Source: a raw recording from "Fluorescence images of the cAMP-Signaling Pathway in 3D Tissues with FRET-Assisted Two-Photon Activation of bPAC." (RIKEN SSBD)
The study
2pabPAC fuses the light-activated adenylyl cyclase bPAC to mTFP1, which absorbs two-photon light and passes the energy to bPAC by FRET, so that cAMP production can be aimed at chosen cells in 3D tissue. PKA activity is read with the FRET sensor Booster-PKA in MDCK cysts and mouse liver.

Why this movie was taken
It is one of several cyst trials, with or without 2pabPAC; this live MDCK (dog kidney) cyst has the sensor but no 2pabPAC, as a control for the light itself. Left: sensor brightness (grey). Right: smoothed acceptor/donor ratio over the baseline median, shaded by brightness, blue (0.80) through cyan, green and yellow to red (1.35 or more); higher means more PKA activity. Channel identity is inferred. Two-photon imaging, 1040 nm; mean of 5 central planes 2 µm apart; 0.166 µm/pixel. Three runs, separated by single black frames: baseline, 0-80 s, every 20 s; after local two-photon stimulation of 3 cells (per file name), 162-732 s, every 30 s; after whole-field one-photon light (probably blue), 774-1044 s, every 30 s. Light was probably given in the pauses; exact times, doses and targets are unknown. There is no motion or bleaching correction, so bleaching can shift the ratio slowly.

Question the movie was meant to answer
Without 2pabPAC, does the PKA sensor ratio change after local two-photon or whole-field light, and if so where and when?

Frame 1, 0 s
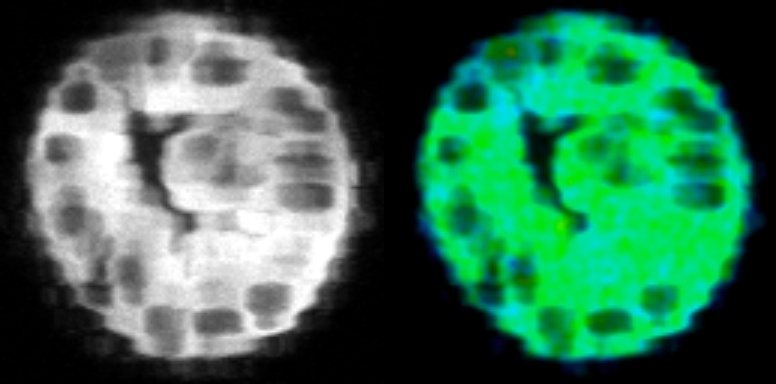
This MDCK cyst is a hollow ball of kidney epithelium, about 56 µm across, one cell layer thick over much of its wall, with basal faces outward and apical faces toward a lumen. Here the lumen is a narrow, branched cleft, with cells bulging into it. Most nuclei lie near the basal side and appear as dark ovals, about 40% as bright as the cytoplasm, because the sensor, tagged NES in the file name, is largely kept out of them; the readout is therefore mainly cytosolic PKA.

In such cells, adenylyl cyclases normally make cAMP, which releases PKA's catalytic subunits, while phosphodiesterases and phosphatases reverse the signal. PKA phosphorylates Booster-PKA, which folds and raises the FRET ratio. These cells carry no 2pabPAC, so light has no introduced cyclase to drive. Any later rise would have to come from an endogenous response or from altered sensor fluorescence. One known endogenous route exists: in confluent MDCK sheets, a calcium transient can release prostaglandin E2, which raises PKA in a disc of neighbours for several minutes (PMC10945702).

The cyst is now at unstimulated baseline, with the ratio near 1 in the cytoplasm. It is not quite even: the cells bulging into the cleft sit about 2% above the cyst average and the dim upper-left cells about 4% below it. These offsets precede any stimulus. Being normalised to baseline, the ratio says nothing about absolute PKA activity. Brightness varies between cells, probably with expression and depth, and over the cyst as a whole is only weakly related to the ratio.

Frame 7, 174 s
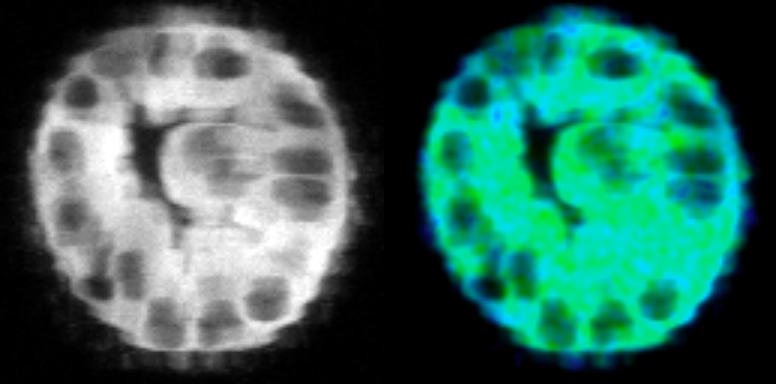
No PKA response appears in the first scan after the local two-photon dose (about 162 s on the recording schedule; the frame labels run slightly ahead). No set of three cells, and no patch spreading from one, rises above its neighbours: cell-sized areas stay within about 2% of the shared course. In 2pabPAC cysts from the same dataset, the targeted cells are already some 15-20% up in the first scan after the dose, so a response of that kind would be plain here. This fits the absence of an introduced cyclase. A slower endogenous response is not yet excluded.

Instead, the ratio has slipped about 4% below its starting value across the whole epithelium. The decline began during baseline, so the stimulus did not start it. The upper wall beside the cleft is lower only because it started lower. The ratio lost about 0.8% per scan in baseline, yet only about 0.5% over the 82 s pause, so the fall follows scanning rather than time. Sensor brightness is down by about 5% too. Both favour bleaching of the sensor by imaging, its acceptor faster than its donor, over a cyst-wide fall in PKA activity, though the latter is not ruled out. The cells keep their shape and the cleft stays open, with no visible sign of photodamage.

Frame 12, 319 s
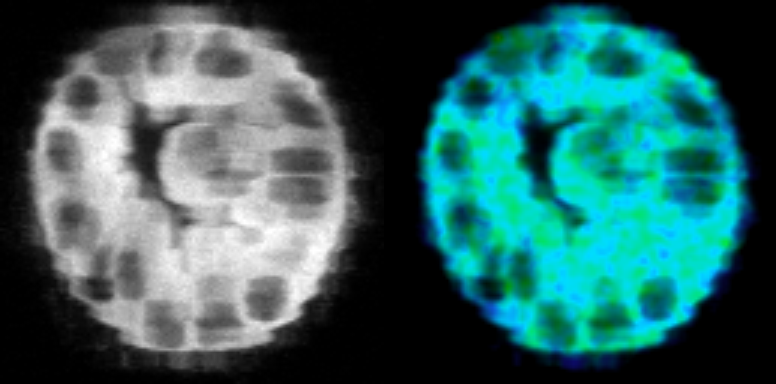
Two and a half minutes after the first post-stimulus scan, the cyst still shows no PKA response to the local two-photon dose. No group of three cells rises, and none spreads a signal to its neighbours, as prostaglandin release would. In a 2pabPAC cyst imaged on the same date, the targeted cells had lost about half of their rise some 80 s after that scan, so the scans here cover the window in which a cyclase-driven response would peak and decay. The endogenous pathway therefore seems not to respond to this light, although a rise of a few per cent could be missed.

Instead, the cytosolic ratio keeps sliding, scan by scan, to about 0.94, and it falls at a similar pace in all parts of the epithelium. The upper wall is still low and the cells bulging into the lumen still slightly high, but these are offsets carried over from baseline; neither leads or lags in time. The fall per scan is already smaller than in baseline, and the sensor has dimmed by about a tenth. A gradual, tissue-wide fall fits cumulative acceptor bleaching better than a local signal, though falling basal PKA activity could contribute. The cells keep their arrangement around an open cleft, with no swelling or extrusion.

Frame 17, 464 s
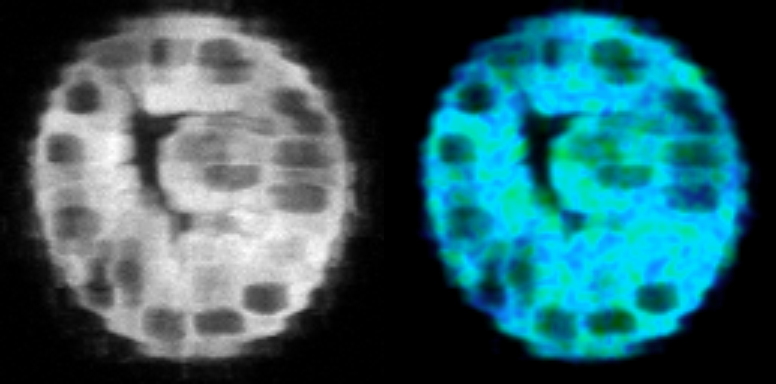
The cyst still shows no PKA response about five minutes after the first post-stimulus scan. No group of three cells departs from the shared decline, which makes even a slow endogenous response, such as stress-driven cAMP production, less likely.

The cytosolic ratio instead falls a little further around the whole epithelium, to about 0.92, and the fall slows to roughly 0.4% per scan. The upper wall remains lowest, and the cells bulging into the lumen remain slightly high, as they were before any stimulus. The lower wall declines in step with the rest throughout. A decline that flattens as the sensor dims, now by about an eighth, again favours acceptor bleaching over a PKA event. The standing offsets could reflect depth, expression or small differences in basal PKA activity; the ratio alone cannot separate these.

One nucleus among the bulging cells looks sharper by 464 s, but nuclear outlines and the cyst edge shift back and forth between scans. This is probably slight movement during scanning rather than cell migration. The wall stays intact and the cleft open.

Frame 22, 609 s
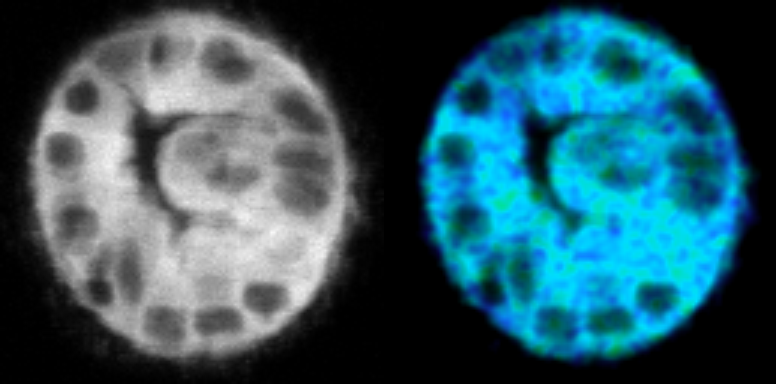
The epithelium still mounts no PKA response, now more than seven minutes after the first post-stimulus scan. No cell or group of three rises and holds above its neighbours, and small high or low specks in the cytoplasm vanish by the next scan, as low-signal noise would. Cell-sized areas stay within about 4% of the shared course in every scan so far. The local light alone therefore seems not to engage endogenous cAMP signalling on this timescale.

The cytosolic ratio edges down to about 0.91, but by only about a quarter of a per cent per scan, a third of its rate in baseline. All parts of the wall share this fall. The cells bulging into the lumen fall slightly faster and have lost about half of the 2% excess they began with, while the dim upper-left cells have fallen slightly less; the regions are converging rather than diverging. Cumulative acceptor bleaching remains the simplest explanation, with the sensor now about a sixth dimmer than at the start, though a slow fall in basal PKA activity is still possible.

The nucleus that looked sharp at 464 s blurs again from the next scan, which supports movement during scanning. The cyst stays intact, with its cleft open.

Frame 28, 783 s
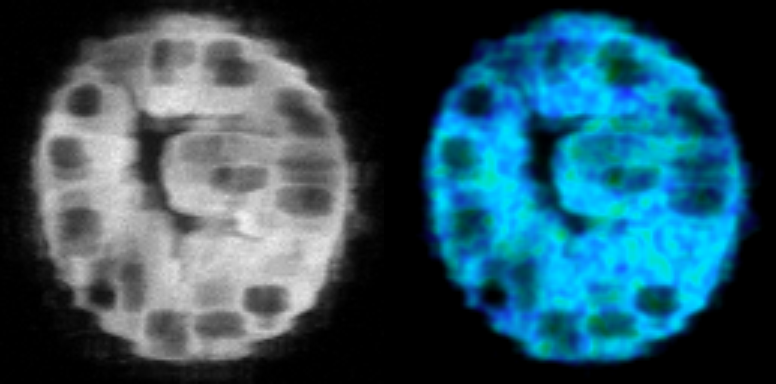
The cyst shows no PKA response in the first scan after the whole-field light, about 774 s on the recording schedule. Every cell was probably exposed, so a response to light itself should raise the ratio across the whole epithelium. Instead it is unchanged across the pause, at about 0.90, with no responding group. In two 2pabPAC cysts from the same dataset, the whole epithelium is already 20-28% up in the equivalent first scan, so the absence here is informative at once; only a slower, endogenous response could still follow.

Before that light, the local two-photon run ended without a PKA rise in any cell, and the ratio drifted only slightly lower, as expected if bleaching continues. The new light adds no clear step down or dimming either; Booster-PKA's fluorophores are red-shifted, which should limit direct disturbance by blue light.

During the pause the whole cyst moves by almost 1 µm and is now cut at a slightly different level, so nuclear outlines change together and the cleft's dim margins look broader while its dark core does not. This is probably a shift of the sample or stage; a coordinated displacement gives no sign that cells reshaped or that the lumen filled.

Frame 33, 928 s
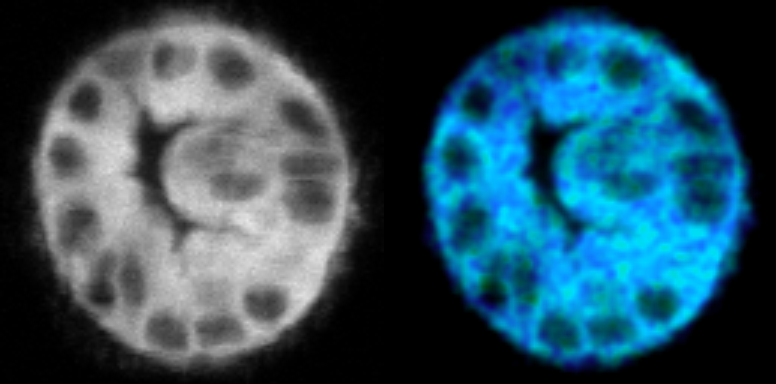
The epithelium still shows no PKA response two and a half minutes after the first scan following the whole-field light. The cytosolic ratio neither rises across the cyst nor climbs and holds in any cell, whereas 2pabPAC cysts given this light are clearly raised within this window. A specked high spot at the luminal edge of the upper wall at 841 s is gone by the next scan, as noise would be. Endogenous cyclases therefore seem not to be driven detectably by either form of light.

The ratio edges lower by about 0.1% per scan, much the same in all parts of the wall; the upper wall is still lowest, as it has been since baseline. The light did not visibly change this slow course, which still fits acceptor bleaching best. One limit remains: nothing so far raises PKA in this particular cyst, so its own sensor's ability to report a rise is inferred from other cysts carrying the same sensor.

The cyst keeps the small displacement it took up during the pause, which points to a lasting shift in position rather than a passing reaction to light. The cells keep their arrangement, with no visible swelling or extrusion.

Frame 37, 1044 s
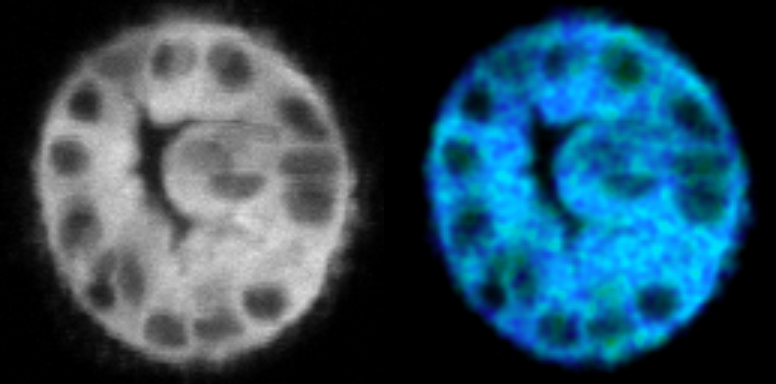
The cyst ends the recording with no PKA response to the whole-field light, four and a half minutes after the first scan that followed it. No cell rises and holds, and the epithelium does not rise as a whole. A small high patch beside a basal nucleus in the lower wall at 957 s is gone by the next scan, too brief and isolated to suggest sustained PKA activity.

The cytosolic ratio slips to about 0.89, with the upper wall still a little lower than the lower wall, as at the start. Across all three runs, the cells show one shared decline of about 12%, fast in baseline and nearly flat by the end, while the sensor loses about a quarter of its brightness. It began before any stimulus and is most simply explained by acceptor bleaching. Without 2pabPAC, then, neither light detectably engages endogenous cAMP-PKA signalling. A response of a few per cent could be hidden by noise or the falling baseline, and this cyst's own sensor was not challenged, although the same sensor rises readily in 2pabPAC cysts.

The epithelium remains intact around its open cleft, and the cyst has neither swollen nor shrunk measurably.

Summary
This MDCK cyst is an epithelium folded around a narrow lumen, with cells bulging inward. Endogenous cyclases make cAMP, which activates PKA; PKA phosphorylates Booster-PKA and raises its FRET ratio, while phosphodiesterases and phosphatases oppose this. The sensor is largely kept out of nuclei, so it reports mainly cytosolic PKA.

At 0 s the ratio sits near 1 in the cytoplasm, and it falls by about 3% during baseline alone. After the local two-photon dose (scans from about 162 s), no group of cells rises. The whole epithelium instead drifts lower, to about 0.94 at 319 s and 0.90 by the end of that run, ever more slowly. After whole-field light (scans from about 774 s), no cyst-wide or cellular rise follows through 1044 s, when the ratio is about 0.89.

The decline is shared, flattens with time, nearly stops during the 82 s pause without scanning, and accompanies a loss of about a quarter of sensor brightness. Faster acceptor than donor bleaching by imaging explains this most simply, though falling basal PKA activity could contribute. The wall stays intact and the cleft open throughout; a shift of almost 1 µm in the second pause moves the cyst as a whole.

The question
No: without 2pabPAC, neither light produces a detectable PKA rise. After local two-photon light, no three-cell group separates from its neighbours at 174, 319, 464 or 609 s. After whole-field light, the epithelium stays low at 783, 928 and 1044 s, and brief high specks do not persist. The only sustained ratio change is a slow, tissue-wide fall that began before either stimulus.

Other cysts of the dataset show what a response looks like. In two with 2pabPAC, three groups of cells stand some 15-20% up in the first scan after the local dose, and the whole epithelium 20-28% up in the first scan after whole-field light. Two further cysts without 2pabPAC show neither. Here, cell-sized areas stay within about 4% of the shared course. The movie therefore excludes a response of 2pabPAC size, but not one of a few per cent, nor a very brief one within the pauses. Targets and doses are unknown, and no PKA activator, such as forskolin, was applied to this cyst.

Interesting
1. No radial wave of PKA appears in over 17 minutes. In confluent MDCK sheets, calcium transients release prostaglandin E2 and raise PKA in surrounding cells for several minutes (PMC10945702). This cyst may lack such transients, or they may be too rare to catch in one short recording. The absence is clear, its cause unknown. Calcium imaging beside Booster-PKA, and added prostaglandin E2, would separate these.

2. The bulging cells start about 2% above the cyst average and end within 1% of it, while the dim upper-left cells start about 4% below and end about 2% below. Cells could differ in basal PKA activity, or background and bleaching could vary with depth and expression. The offsets are moderately certain, their cause uncertain. A phospho-dead sensor, imaging at several intervals, and a PKA inhibitor would separate these.

3. Cells bulge into the cleft throughout, so the lumen is not a simple sphere. This could reflect incomplete lumen opening, local multilayering, or a fold cut by these planes. The arrangement is clear, its origin unknown. Full z-stacks with podocalyxin and ZO-1 staining would show polarity, and forskolin could test whether cAMP-driven fluid secretion opens the lumen.

